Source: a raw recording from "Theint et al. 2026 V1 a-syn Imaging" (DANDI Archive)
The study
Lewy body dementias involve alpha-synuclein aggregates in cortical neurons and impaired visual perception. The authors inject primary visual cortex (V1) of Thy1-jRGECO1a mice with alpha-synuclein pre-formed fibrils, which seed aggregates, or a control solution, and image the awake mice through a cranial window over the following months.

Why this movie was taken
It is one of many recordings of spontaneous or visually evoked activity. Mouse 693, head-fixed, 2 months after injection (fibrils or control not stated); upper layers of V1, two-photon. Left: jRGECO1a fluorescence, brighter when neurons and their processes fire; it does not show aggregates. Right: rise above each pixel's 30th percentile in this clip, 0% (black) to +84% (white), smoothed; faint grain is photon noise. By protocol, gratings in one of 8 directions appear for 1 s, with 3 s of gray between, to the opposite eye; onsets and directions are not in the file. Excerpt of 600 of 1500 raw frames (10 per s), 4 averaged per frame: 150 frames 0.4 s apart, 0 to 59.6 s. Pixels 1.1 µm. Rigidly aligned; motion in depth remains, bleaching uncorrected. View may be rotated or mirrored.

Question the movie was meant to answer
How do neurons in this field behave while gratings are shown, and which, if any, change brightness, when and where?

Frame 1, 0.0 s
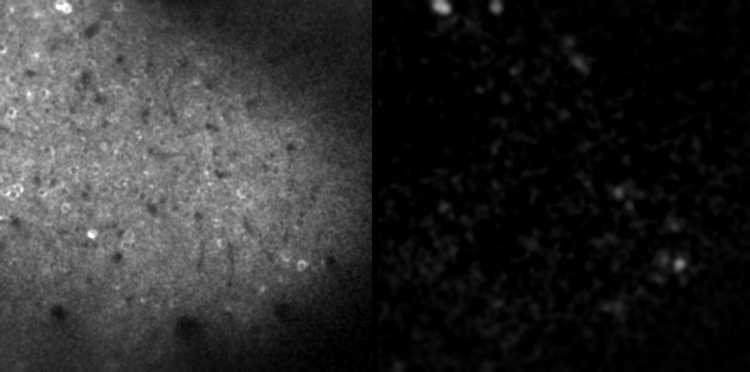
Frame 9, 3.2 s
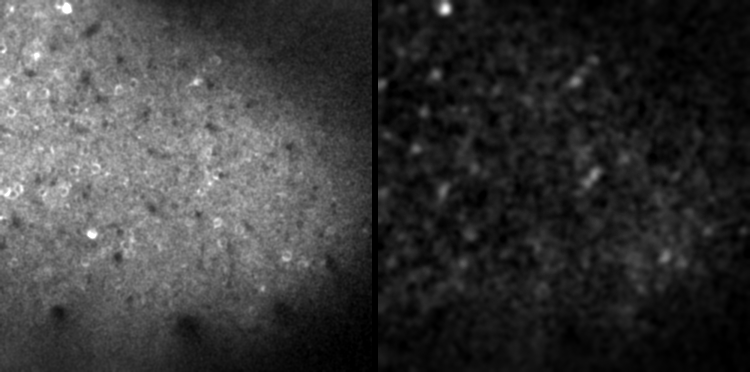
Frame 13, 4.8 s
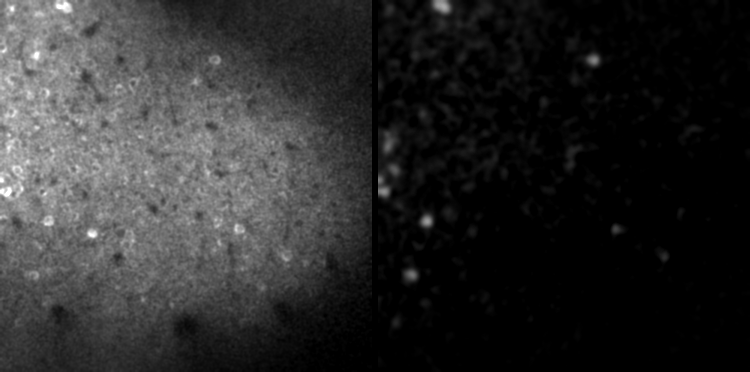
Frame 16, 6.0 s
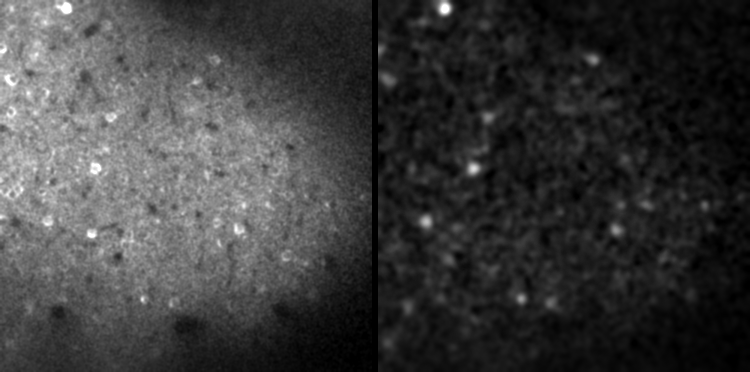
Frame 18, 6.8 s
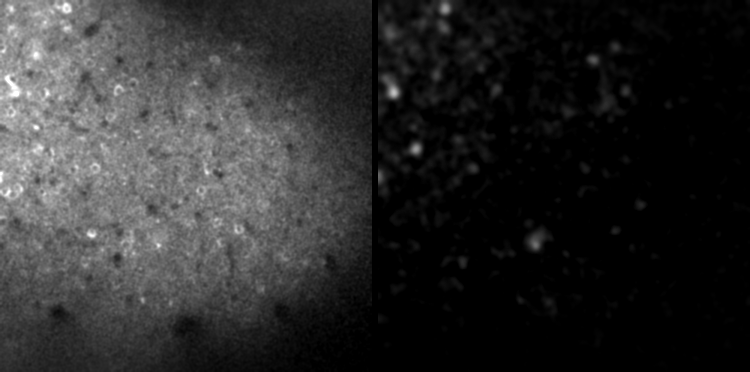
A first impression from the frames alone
Two parts of the V1 field take opposite turns within each 4 s cycle. Seen: neuropil surges toward the upper left near 2.8, 6.4, 10.0, 22.0, 34.4, 42.0, 46.4, 50.4 and 58.0 s. At other phases the lower right is raised alone, most clearly at 12.8-13.2 and 31.6-32.0 s. My earlier measurement gave an upper-left bias 1.6 to 2.8 s into 14 of 15 cycles. Established: gratings drive neuropil, and mouse V1 is retinotopic. Inference: a 1 s grating with 3 s of gray could drive one part of the map while the other responds at offset, or is suppressed and rebounds. A full-screen grating in the background would not by itself predict opposite signs over a few hundred µm. This is the strongest spatial structure in the clip.

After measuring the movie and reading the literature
Visual responses differ across a V1 field
While a mouse watched gratings that by protocol come every 4 seconds, one part of the imaged patch of visual cortex repeatedly brightened relative to another part about 0.3 mm away (in 13 of 15 cycles), but the two parts mostly rose and fell together rather than taking opposite turns.

First, what could not be tested: stimulus onsets and directions, the field's retinotopy, a calcium-independent channel and the injection group are unavailable. The cause is therefore inference.

Mouse V1 is a map of visual space, and the mesh of axons and dendrites between cell bodies (neuropil) brightens with gratings. The first reader proposed that the upper left and lower right of this field take opposite turns in every 4 s cycle.

Seen. A regional difference is real. With the field average removed, the leading pattern is a smooth upper-left to lower-right gradient. Folded at 4 s, the difference swings from about -2.5% to +2.3% (p=0.0007) and favours the upper left at 1.6-2.8 s in 13 of 15 cycles. Small, locally background-subtracted cell spots weighted by the same map follow it (r=0.71, permutation limit 0.36). The difference is locked in 3 of 3 grating movies, one per mouse, and 0 of 3 black-screen movies, where the same test finds this movie's pattern once it is added at 0.75 strength. Displacement and sharpness do not explain it; a few dim or vessel areas follow it weakly. Frame averaging and excerpting were the same in the unlocked movies.

Also seen: 'opposite turns' is too strong. The two parts correlate at +0.65 without lag and oppose each other in 8 of 150 frames. The upper left locks alone; the lower right does not. The lower-right-only frames near 13 and 32 s are genuine patches but fall at different phases. About 82% of the difference is unlocked. In the two other grating movies, opposed frames are 3 and 2 of 150.

Against a simple account: unequal strength alone is not enough, because locking survives removal of a scaled field average in all three grating movies. The lower right drops at the switch (p=0.019), its cells dip (p=0.005, uncorrected), and the two folded courses correlate only 0.44, with an interval from -0.08 to 0.82. Split-half prediction of this movie's courses fails, so their shape is poorly known. On an assumed common clock, mouse 342 agrees with this movie within 0.3 s and mouse 600 does not.

Inferred. Parts of the field follow the gratings with different strength and timing, probably because of their retinotopic place. Suppression of the lower right remains possible (12%).

Literature. The preprint could not be opened; the record describes no such analysis. Grating-driven neuropil coherent over 200 um with slight inhomogeneity is published (PMC5519560). This is a new example, with a hint of differing time course.

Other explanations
1. True alternation (one part at onset, the other suppressed, or responding at offset): about 12%. For: the folded difference changes sign; LR drop at the switch (p=0.019); LR cell dip (p=0.005); a second time course is required beyond gain. Against: UL and LR correlate +0.65, LR neuropil not locked alone (p=0.32), 8-11 of 150 frames opposed, LR-alone episodes at scattered phases, 0 of 2 grating replicates.
2. Tilt, focus or motion: about 3%. Against: residual local displacement vs PC1 |r|<=0.20; focus index r=-0.19 (UL), 0.01 (LR); no locking on a black screen. Less clean: LR fine-structure contrast r=-0.41 and LR vessel contrast r=-0.24 with PC1; the first is expected if LR cells brighten, the second is small and unexplained. Motion in depth locked to the gratings cannot be fully excluded.
3. Laser, gain, bleaching or monitor light: about 2%. Common gain cancels in the difference; an additive leak should move dim areas most, but the dim upper-right corner has r=0.02 with PC1. Less clean: the LR corner (r=-0.28) and vessels (-0.32 to +0.31) follow PC1 weakly, probably glow from nearby tissue. Shared fluctuations contaminate each absolute trace: the dark corner follows the field mean at r=0.93.
4. Chance or spontaneous patches: the LR-alone frames may well be spontaneous or direction-dependent (similar residual patches occur on a black screen); the averaged locking is not chance.
5. Slow travelling wave: 0.25 Hz phase drifts about 1.4 s across the field, but cross-correlation peaks at zero lag and LR amplitude (0.9-2%) is near neighbouring frequencies (0.5-1.4%).
6. Alpha-synuclein patches: untestable, injection group unknown.

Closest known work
PMC5519560 (2017; passages opened): nearest. Two-photon neuropil responses to moving gratings in mouse V1 are strong, reliable and coherent over at least 200 um, noise correlation falling about 11% by 200 um, with 'a small amount of spatial inhomogeneity'. Same: gratings drive mostly shared neuropil with mild spatial differences. Differs: Oregon Green BAPTA/GCaMP6s, shorter stimuli; no two-region time course in the passages read. What is left as new: only that, over about 280 um, the time course as well as the size appears to differ, in three jRGECO1a clips.
PMC10409754 (2023; passages opened): in mouse superior colliculus, grating edges evoke the largest responses at their retinotopic place. Differs: colliculus, not V1.
PMC5370321 (2017; passages opened): V1 colour bias by retinotopic position, intermingled within several hundred um. Differs: colour stimuli.
PMC5550430 (2017; passages opened): widefield retinotopy and standing waves in awake V1; the waves are epileptiform.
PMC8643497 (passages opened): alpha-synuclein two-photon cortical study; passages found do not concern gratings.

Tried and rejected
- Unequal gain as the whole explanation: rejected; locking survives removing a scaled field mean in 3/3 grating movies. An earlier draft leaned on it.
- A common protocol clock as proof of onset timing: not supported, mouse 600 is about 0.9-1.1 s later.
- Best-of-ten-phases cycle counting: weak (13 of 15, p=0.037).
- Repeat of a direction sequence every 8 cycles: no (lag-8 correlation -0.04).
- Sham non-cell pixels: r=-0.55 with the neuropil difference, cell pixels +0.71; sham pixels are partly the complement of cells in a band-pass image, so not a clean control. Label permutation used instead.
- UL soma box alone: not locked (p=0.90). UL-LR soma boxes p=0.07, diagonal split p=0.015; all cells p=0.64. Some detected spots lie in dim borders. Bootstrap over cells gives r with the neuropil difference 0.20-0.64.
- Shifts, focus, dark corners: do not explain PC1.
- Projection, averaging, excerpting: averaging 4 raw frames makes exactly 10 bins per 4 s and could blur onsets by 0.4 s, but the same processing leaves 3 of 3 black-screen movies unlocked. Choosing this excerpt, 15 cycles of 1500 frames, limits precision. Per-pixel baselines of the right panel were not used for the numbers; tile traces came from the left panel with stated contrast and gamma inverted.
- No repeated frames: minimum frame-to-frame change 7 gray levels; 0.05% saturated.

